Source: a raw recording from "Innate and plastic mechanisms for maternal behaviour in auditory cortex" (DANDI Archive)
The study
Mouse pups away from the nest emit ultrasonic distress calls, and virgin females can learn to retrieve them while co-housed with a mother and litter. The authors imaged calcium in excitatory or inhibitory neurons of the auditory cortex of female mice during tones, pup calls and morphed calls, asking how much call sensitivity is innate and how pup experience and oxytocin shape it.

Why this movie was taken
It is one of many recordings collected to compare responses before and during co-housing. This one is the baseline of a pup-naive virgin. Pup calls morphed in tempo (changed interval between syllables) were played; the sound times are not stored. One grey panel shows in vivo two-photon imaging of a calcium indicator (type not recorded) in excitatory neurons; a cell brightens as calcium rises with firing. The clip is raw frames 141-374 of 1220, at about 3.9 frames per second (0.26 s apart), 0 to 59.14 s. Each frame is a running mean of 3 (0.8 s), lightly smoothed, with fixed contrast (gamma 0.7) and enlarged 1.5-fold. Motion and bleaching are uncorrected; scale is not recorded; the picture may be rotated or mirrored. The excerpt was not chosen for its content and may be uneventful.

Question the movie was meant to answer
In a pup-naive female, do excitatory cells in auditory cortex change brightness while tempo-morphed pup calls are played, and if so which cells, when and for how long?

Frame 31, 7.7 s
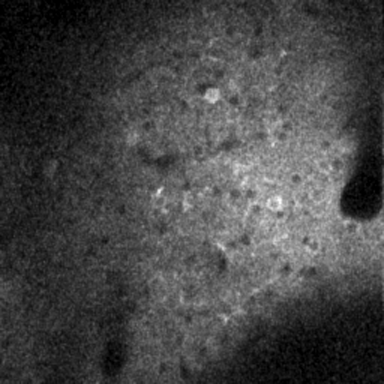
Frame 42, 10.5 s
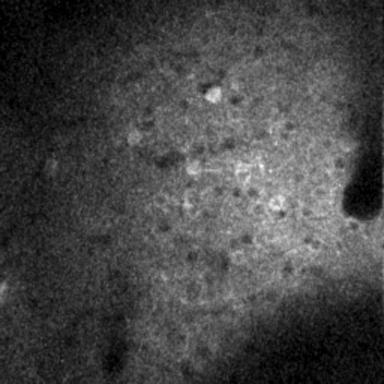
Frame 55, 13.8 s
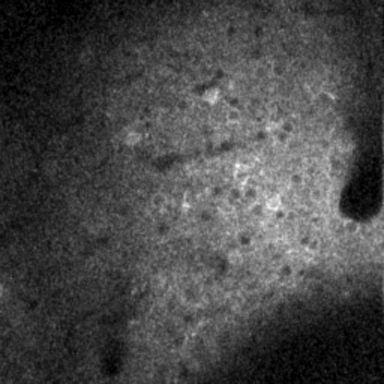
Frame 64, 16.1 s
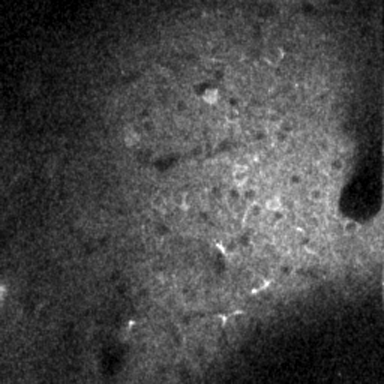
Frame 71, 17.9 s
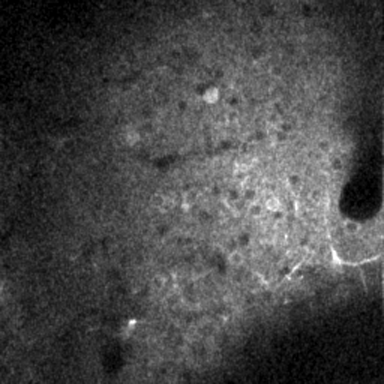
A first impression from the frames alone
A process lights without the soma, and later lights before that nearby neuron's burst. Seen: a short process flares at about 5.6-7.7 s with no obvious rise in the leftmost central soma. A segment at what looks like the same place is lit by 36.9-37.1 s, before that soma and its radiating arms peak at 37.9-38.1 s, and is still visible at 38.4 s. Inference: if it belongs to this neuron, it could show a local dendritic calcium event first isolated from the soma and later preceding somatic firing. In-vivo dendrite-first events would be informative about how sparse firing is gated. It could equally be another cell's dendrite or an axon sharing input. The notes did not link the two episodes.

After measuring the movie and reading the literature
Flaring process probably belongs to another neuron
A short bright thread near a cortical neuron does flare without it, but the thread stayed dark in three of that neuron's four whole-cell bursts across two recordings of one field, so it is more likely part of some other cell, although its connection could not be traced.

The connection between segment and neuron could not be traced, because no volume stack exists; whose process this is therefore remains inference. All counts concern one segment and one neuron in one field of one mouse.

The first reader saw a short process flare alone, then light again before a nearby neuron's burst, and suggested a dendrite acting before its soma. The flares are real: after registration both fall on the same 10-pixel structure, at 21 and 14.5 noise SD, and during the first the soma stays flat.

The order is the weak point. The segment does rise before the large burst at frames 148-150, but the neuron's soma and arms had already lit faintly at 139-142, while the segment was dark. It rose at 143.

A second recording of the same field, rec_15980919, gives the best test. The segment flares six times with no arm event. In the neuron's one full burst the arms reach 11.7 SD and the segment 0.1. Over both movies, three of four whole-cell events leave the segment dark and seven of eight segment flares lack an arm event. The single overlap is at chance for every threshold tried (p 0.40-0.55), whereas the arms track the soma (p<0.001). Two of the three misses were weaker events, so the claim leans on one strong burst.

Some measurements go the other way. The segment has a second bump during the main burst; soma signal is slightly raised during flares (p=0.08); counted by soma alone, three of six events touch a flare; and the gap toward the neuron rises a little in some flares, though it follows the segment and not the soma. A triangular neighbour overlaps the segment in three of its four events (p about 0.02, uncorrected), yet its largest event leaves the segment dark. Its process, or input shared by both cells, remains possible.

Processing is unlikely to have made this. The three-frame mean blurs timing by one frame, less than the 3-4 frame lead, and cannot create dark segments during bursts. A single optical plane does matter: it hides connections and invites false pairing. The 59-second excerpts limit the sample to eight flares and four bursts. Focus loss is unlikely, as the segment lit one frame after the first missed event.

Another cell's process is the best reading, at about 82%. The nearest papers opened, PMC6974354 and PMC6821494, already describe this pitfall. The source paper could not be opened. Cause, and any link to the calls, are untested.

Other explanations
1. Distal dendrite of this neuron with local events: about 9%. For: the four counter-measurements above, and a short arm pointing that way. Against: not lit in the 11.7 z burst; 7 of 8 flares without an arm event.
2. Process of the triangular cell at about x176-180,y197: about 5%. For: 3 of its 4 events overlap segment flares, p 0.015-0.05 at segment thresholds 3-4, p 0.15-0.23 at threshold 6, uncorrected for multiple tests. Against: its largest event (30 z, frames 181-199 of rec_15980919) leaves the segment at 0.2 z; correlation -0.02; 5 of 8 segment flares occur without it. Shared input to two cells fits equally well.
3. Rim of the neighbouring ring-shaped cell: about 2%. Ring ROI at most 3.1 z, with small rises near some flares.
4. Motion, focus, saturation or averaging: about 2%. See full report.
Shared input or sound drive is compatible with explanation 1 and untestable, as sound times are not stored.

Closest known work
Nearest, PMC6974354 (opened, passages): layer 5 V1 neurons; 1.4% of tuft events lacked a somatic event, about 40% of somatic events faded before the tuft, and other labelled cells' axons or dendrites can mimic local dendritic signals. Same: process-only flares near a soma. Differs: sparse labelling with reconstruction there, dense labelling and no stack here.
PMC6821494 (opened, passages): L2/3 and L5 motor cortex; isolated branch events rare, and crossing axons or boutons would appear as strongly independent dendrite activity. Same pitfall; targeted 15 Hz imaging.
PMC6664352 (opened, passages): review; general.
PMC8387235 (opened, passages): related maternal work with photometry; not dendrites.
PMC9233502 (not opened): tuft and basal dendrites in auditory cortex after fear conditioning.
Nothing is left as new beyond this one example of a known pitfall.

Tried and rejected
First registration script failed, replaced in a check. Ring cell, motion and saturation rejected as sources. Triangular neighbour first dismissed on correlation alone; re-tested in a check and kept as a minor rival. My earlier statement that the gap never lights was withdrawn. A segment-seeded correlation map found only small spots (r 0.45-0.67), different in the two movies, so no parent soma was found. A check's event table pads events by 2 frames, which credits the segment with the first soma event; checks give the unpadded values.

